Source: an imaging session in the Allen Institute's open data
# The busiest cells in this patch of visual cortex fall nearly silent during strong drifting stripes

For six minutes in the middle of this session, a mouse sat still in front of a plain grey screen. The excitatory neurons in the upper layers of its primary visual cortex were more than twice as active then as they were during strong drifting stripes. Over half of that activity came from just 34 cells. When high-contrast stripes appeared, those cells all but stopped within about a tenth of a second, and a few normally quiet neighbours, different ones for each direction of motion, fired instead.

In this patch of cortex, contrast reduced total activity, mostly by silencing those 34 cells, and changed which cells produced it. The firing that remained specified the direction of motion almost perfectly.

## The circuit and the experiment

Layer 2/3 of primary visual cortex receives visual signals from layer 4 and passes them on to other cortical areas. Its excitatory pyramidal cells excite one another and are restrained by several kinds of inhibitory interneuron. Two kinds oppose each other: somatostatin cells inhibit pyramidal cells, and VIP cells inhibit somatostatin cells. Millman and colleagues (2020, eLife) found that large, high-contrast gratings drive somatostatin cells and suppress VIP cells, whereas faint gratings favour VIP cells. They also found many layer 2/3 pyramidal cells that prefer low contrast. Suppression below the blank-screen level by gratings of all directions, however, was common in their VIP cells and rare in the other cell classes.

Here a four-month-old female mouse expressed the calcium indicator GCaMP6f in upper-layer excitatory neurons of the Cux2 line. A two-photon microscope followed eight planes, 87 to 244 micrometres deep, in one column about 400 micrometres wide, at 9.5 images per second. The mouse was free to run and had no task. No pupil or eye measurements were available.

Gratings drifted in one of eight directions for two seconds, separated by one second of grey. In the first and third blocks, contrast varied from 5% to 80% at a drift rate of 1 Hz. In the second and fourth, contrast stayed at 80% and the drift rate varied from 1 to 15 Hz. Thirty of the 1,120 trials were blanks. The long grey interval fell between the second and third blocks.

Counting cells seen in several planes only once left 520 neurons. Of these, 339 produced at least ten clear calcium events in the hour and are called active below. An event probably marks a burst of spikes, so event rates understate firing. The focus probably drifted a little over the hour, which matters for comparisons between blocks but not between interleaved contrasts. All measurements come from this one session; the proposed mechanisms were not tested.

## A tenth of the cells supply half of the resting activity

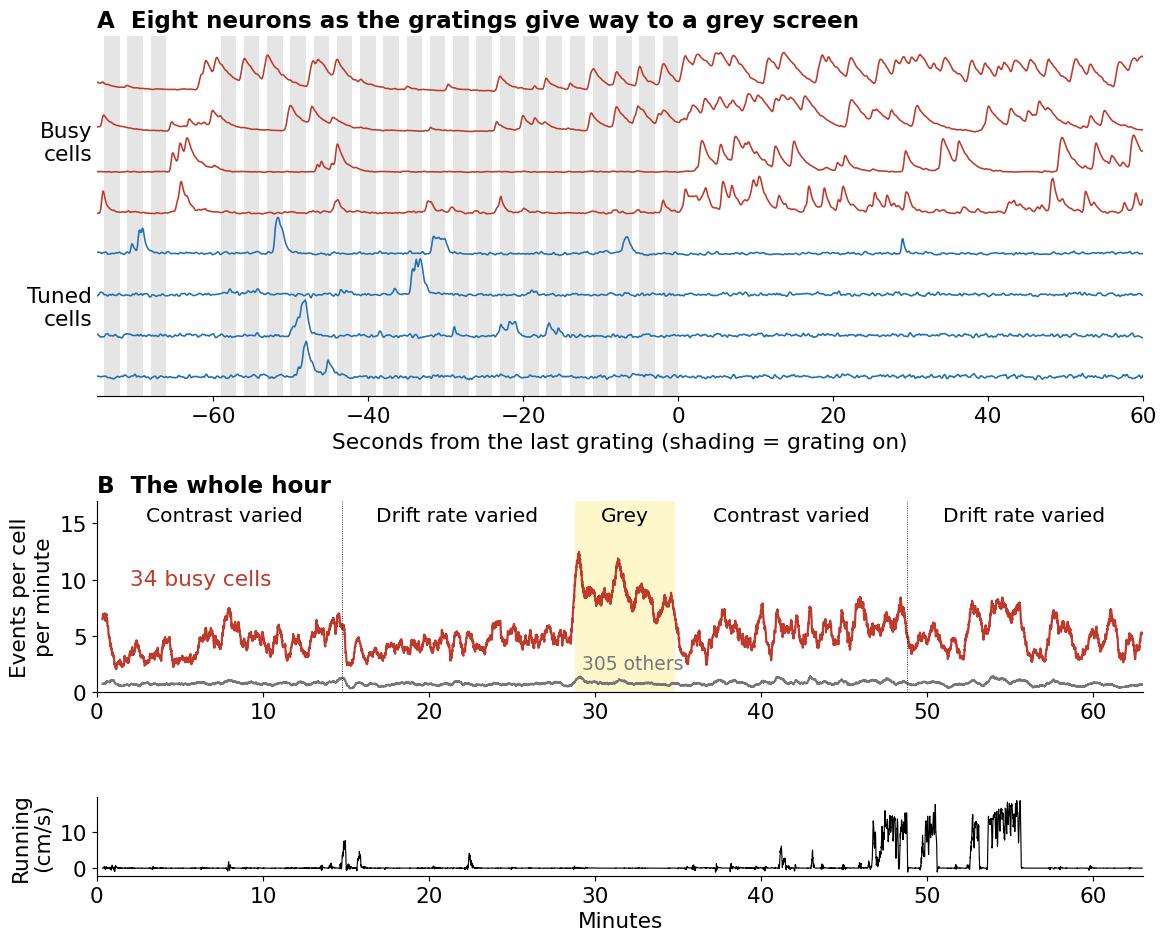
On the grey screen, the median active cell produced fewer than one event per minute, and 53 cells produced none. The top tenth, called the busy cells here, averaged 8.9 per minute and supplied 54% of all events. This ranking was a lasting property of the cells. During blank trials scattered through the rest of the hour, the same 34 cells supplied 49% of events.

The busy cells did not fire as a team. Their second-by-second activity on the grey screen was almost uncorrelated, with a mean pairwise correlation of 0.02, although they shared a weak slower fluctuation, about 0.08 over ten-second stretches. They were scattered across the field. Nor was their firing due to locomotion, since the mouse never ran during that interval.

They also looked different. Their outlines were a little wider than those of the other active cells, about 15.5 against 13.7 micrometres, and their resting fluorescence above the surrounding tissue was nearly three times as high. Their calcium events faded more slowly, typically halving in 0.5 seconds against 0.2. Several of the busiest had brightly filled cell bodies and visible radiating dendrites.

One guess is that each sits close to its own firing threshold, through high excitability or steady input. They could be a distinct pyramidal type or the tail of a continuum. Brightness also makes events easier to detect, and filled cell bodies with slow signals can mark heavy indicator expression, which might itself alter a cell. The recording cannot settle which applies.

## Contrast turns the population down and erases the ranking

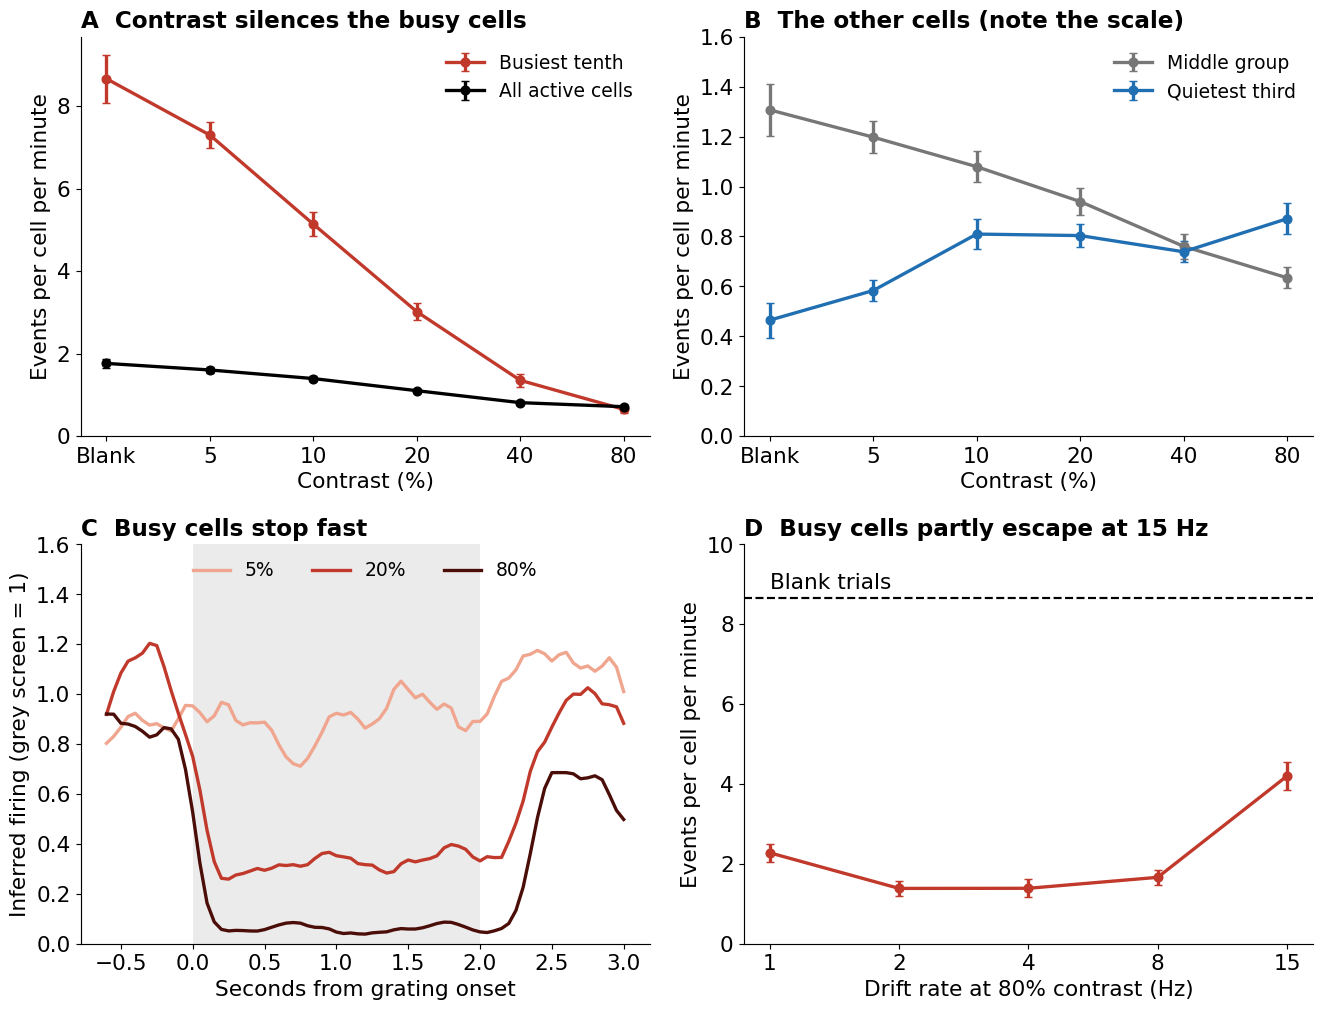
Across all active cells, the event rate fell steadily with contrast, from 1.76 per minute on blank trials to 0.71 at 80%. That is a drop of 59%, with a 95% confidence interval of 53 to 66%. Individually, 77 cells decreased significantly with contrast and only 16 increased, taking all directions together. (Error bars in the figures are standard errors.)

The busy cells, identified from the grey interval alone, fell furthest and accounted for about four-fifths of the population's loss. They went from 8.7 events per minute on blanks to 5.1 at 10% contrast, 3.0 at 20% and 0.65 at 80%, a loss of 92%. Thirty of the 34 declined significantly, and about a third produced no event in any of the 109 strongest gratings of the contrast blocks. Those with brief calcium events were silenced as thoroughly as those with slow ones.

The middle of the population lost about half its events. The quietest third went the other way, from 0.46 to 0.87 per minute, although its average fluorescence barely changed. At 80% contrast the three groups had nearly converged. The busy cells now supplied 9% of events, about their share by number. Among active cells, grey-screen rate predicted the rate on blanks, with a rank correlation of 0.55, but hardly at all during strong gratings, at −0.10.

The suppression appeared in both contrast blocks and was as large, 64%, when the mouse was still. Running speed did not depend on contrast. The diffuse glow of surrounding axons and dendrites also dimmed during gratings, but subtracting it in full still left 123 cells whose fluorescence fell with contrast against 20 whose fluorescence rose. The bright cells do magnify the effect: among the dimmer half of active cells, events fell by only a tenth to a third, depending on how brightness is judged.

A likely mechanism is broad inhibition that grows with contrast, as expected if large gratings recruit somatostatin cells. A cell then keeps firing only when the grating supplies enough specific excitation to overcome it. Inhibition will be most visible in cells that have resting activity to lose, so these data do not show that the busy cells receive more of it.

## Silence comes quickly and lifts more slowly

The busy cells' inferred firing was halfway to its floor within about 0.1 seconds of the onset of a strong grating. That is the limit of the imaging, whose blur in time makes the fall in the figure seem to start early. Firing stayed low for the full two seconds and recovered halfway about 0.35 seconds after the grating vanished. During the stimulus blocks, these cells therefore did much of their firing in the gaps. The speed and the repeated recovery fit synaptic inhibition or loss of input much better than a change in blood flow or alertness.

Gratings drifting at 2 to 8 Hz held the busy cells to about 1.5 events per minute. At 15 Hz they partly escaped, to 4.2, and 33 of the 34 fired more. The escape occurred in both drift-rate blocks but was much larger in the later one. The population's signal about direction also weakened at 15 Hz. Probably the visual pathway follows such fast motion poorly, so that a physically strong grating acts like a faint one.

Local inhibition is not the only candidate. Saleem and colleagues (2017, Neuron) described a rhythm near 60 Hz that reaches visual cortex from the thalamus, is prominent on a grey screen and is suppressed by contrast. Grey is thus an active input condition, and the busy cells might be losing a drive that contrast removes upstream.

## Fewer cells fire, yet direction becomes clearer

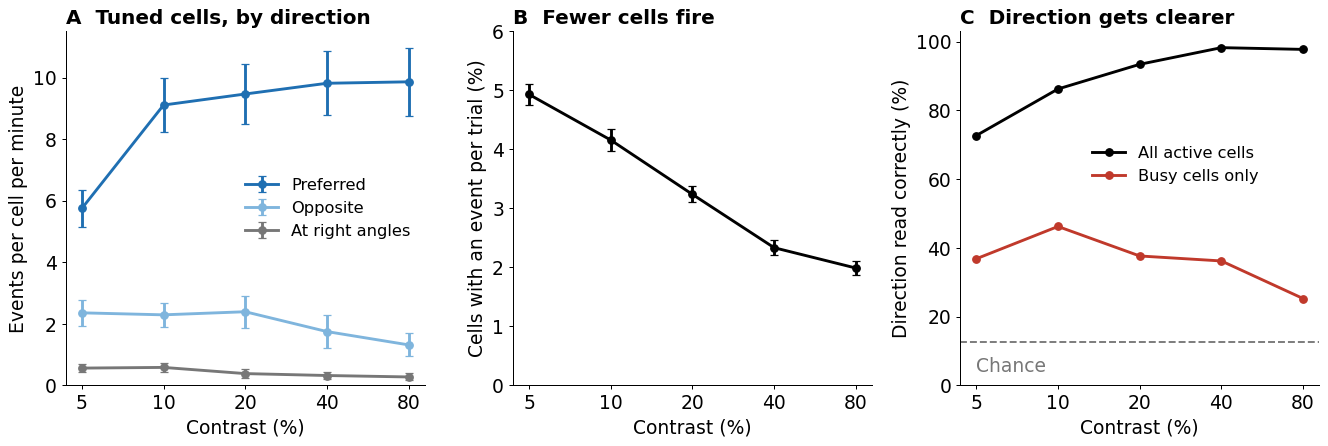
Under the general suppression lay a conventional code for direction. The firing of 144 active cells, 42%, depended significantly on which way the grating moved.

Tuned cells outside the busy group were remarkably sensitive. With each cell's preferred direction taken from one contrast block and its response from the other, they produced 5.8 events per minute at just 5% contrast, against about 1 on blanks. They reached 9.1 at 10% and only 9.9 at 80%. On average, then, an eightfold increase in contrast added almost nothing to the preferred response; judged by the size of the calcium signal, it even shrank it by about a fifth. What it mainly did was trim other responses. Firing to the opposite direction fell from 2.3 to 1.3 events per minute, and firing to motion at right angles from 0.6 to 0.3.

The flat average hides cells with different tastes. Of 122 cells tuned in the contrast blocks, 30 responded best at 5 or 10% in both blocks, and 26 at 40 or 80% in both, where chance would give about 20 of each. The cells favouring low contrast showed no significant shared direction. At 5 to 20% contrast, however, the population as a whole fired most to the direction presumed to run from front to back, 1.8 events per minute against 1.4 for the others. Millman and colleagues reported a slight bias the same way.

On an average trial, 4.9% of active cells produced an event at 5% contrast and only 2.0%, about seven cells, at 80%. Yet direction could be read from the population's fluorescence on held-out trials with 73% accuracy at 5% contrast and 98% at 80%. Chance was 12.5%, and shuffled trials gave 13%.

Sparseness in itself did not help. Busy cells made up about 70% of the cells that dropped out. And for any given grating, trials on which fewer cells fired were read slightly less accurately, 86% against 91%.

The busy cells were not blind to direction. Alone they gave 46% accuracy at 10% contrast, falling to 25% at 80%. But leaving them out cost the population only a few percentage points at the faintest contrast and essentially nothing above it.

The tuned cells' behaviour is what one expects when excitation and inhibition rise together. At a cell's preferred direction the two would roughly cancel as contrast grows, and at other directions inhibition would win. One guess at the benefit is that a downstream area receives a signal on a quieter background.

## The shallow planes are the more suppressed

In the four planes from 87 to 150 micrometres, strong gratings cut events by 75%. In the four from 183 to 244 micrometres they cut them by 43%. Busy cells lost about 90% of their events at either depth, but they made up 16% of active cells in the shallow group and 6% in the deep group. Tuned cells showed the reverse pattern, 30% against 52%.

Image quality is unlikely to be the whole explanation, because both differences in composition remained among the cells with the clearest signals. The gradient was not smooth, though, and a few cells can dominate any one plane. The deepest plane had as few tuned cells as the shallow ones, 31%. The plane at 110 micrometres lost only about a third of its events, largely because of one strongly driven cell.

O'Herron and colleagues (2020, eNeuro) found that the fraction of cells responding to gratings nearly doubles from upper layer 2 to layer 4. This session suggests that some apparently unresponsive shallow cells do respond, by stopping. Plausibly the deeper cells receive more direct excitation from layer 4 to set against the inhibition.

## Suppression is weaker in long runs of strong gratings

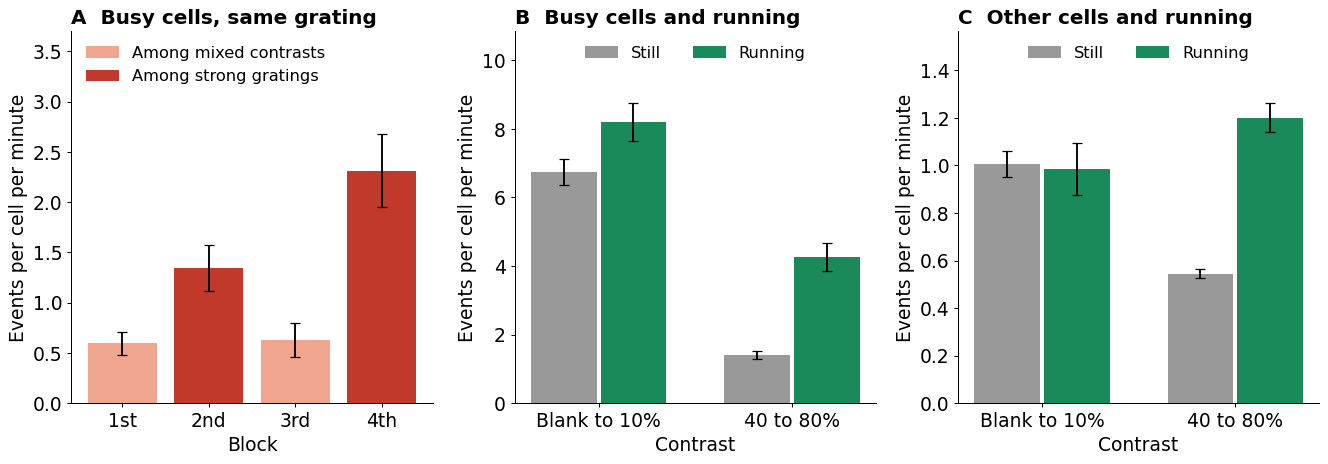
One stimulus, the 80% grating drifting at 1 Hz, appeared in all four blocks. With the mouse still, the busy cells produced 0.6 events per minute to it when it was mixed with fainter gratings, and 1.8 when every grating was strong. Across the four blocks the rates alternated: 0.6, 1.4, 0.6 and 2.3. Steady drift over the hour cannot produce that pattern. Even so, there were only two blocks of each kind, and they differed in drift rates as well as in contrast.

The single preceding trial mattered very little. Its contrast had no detectable effect on the busy cells' next response. Tuned cells did not tire from one repeat either: when their preferred direction came twice in succession, the second response was 103% of the usual size, with an interval of 91 to 114%. The other cells fired about a tenth less after a strong grating than after a faint one, a marginal effect.

When the second block ended, the population overshot. It produced 2.7 events per cell per minute in the first 20 seconds of grey, compared with 1.4 in the last minute. This happened once and coincided with small movements of the wheel, so arousal may have contributed.

One reading is that whatever suppresses the busy cells adapts over many trials. Their firing during strong gratings did build up over the first minutes of the second block, but it was high from the start of the fourth, so slow changes in alertness or excitability remain possible. There is precedent for adaptation on a shorter timescale: Heintz and colleagues (2022, Nature Communications) found that many pyramidal cells gain responsiveness during sustained high contrast, and traced this to a subset of somatostatin interneurons.

## Running lifts activity during strong gratings

The mouse ran for 9% of the session, typically at about 11 centimetres per second, mostly in a few long bouts late in the hour. In the second half of the session, 72 active cells fired significantly more during running and 17 fired less, where chance would give about eight of each. Among the busy cells, 13 rose and a few fell.

The effect depended on the stimulus. During gratings of 40 to 80% contrast drifting at up to 8 Hz, running raised the rate of the 305 other cells from 0.54 to 1.20 events per minute, abolishing their net suppression by contrast. It made no detectable difference to them at 15 Hz, or during blanks and faint gratings, 1.01 against 0.99. Only 19 blank or faint trials fell during running, too few to exclude a rise of a third, and Millman and colleagues did find that running enhanced layer 2/3 responses to faint gratings. The busy cells rose from 1.4 to 4.3 during strong gratings, an uncertain estimate given so few bouts, and remained well below their rate during faint ones. Movement of the brain is an unlikely cause, since it should add false events whatever is on the screen.

This fits the known recruitment of VIP cells during running, which could loosen inhibition just when it is strongest. Stronger visual excitation would fit as well, and other work shows that running can also activate somatostatin cells during large stimuli (Dipoppa and colleagues, 2018, Neuron).

The extra activity did not improve the code. A readout based on the first half of the session identified direction on 90% of later still trials and 74% of running trials. Giving each state its own equally trained readout narrowed the gap to 79% against 73%, within sampling error, though event counts alone also favoured stillness. Larger surveys find better decoding during running (Christensen and Pillow, 2022, Nature Communications). Here the loss was concentrated in the last long bout, so an unmeasured change in the eye could be responsible.

## What remains open

The main unknown is the identity of the busy cells. Their genetic label says excitatory, yet their suppression by contrast resembles that of VIP interneurons, and no independent marker was available. Epileptiform discharges have occasionally been seen in this mouse line (Steinmetz and colleagues, 2017, eNeuro), but nothing here looked like them: no more than 5% of active cells ever began events within the same third of a second.

The gratings had a single stripe width, and the cells' receptive fields were not mapped. Smaller or finer patterns might excite the very cells that these gratings silenced. What this session establishes is narrower: in one column of layer 2/3, a grey screen sustained vigorous firing in a small, stable set of neurons, and a strong grating replaced it with sparser firing that identified the direction of motion almost perfectly.

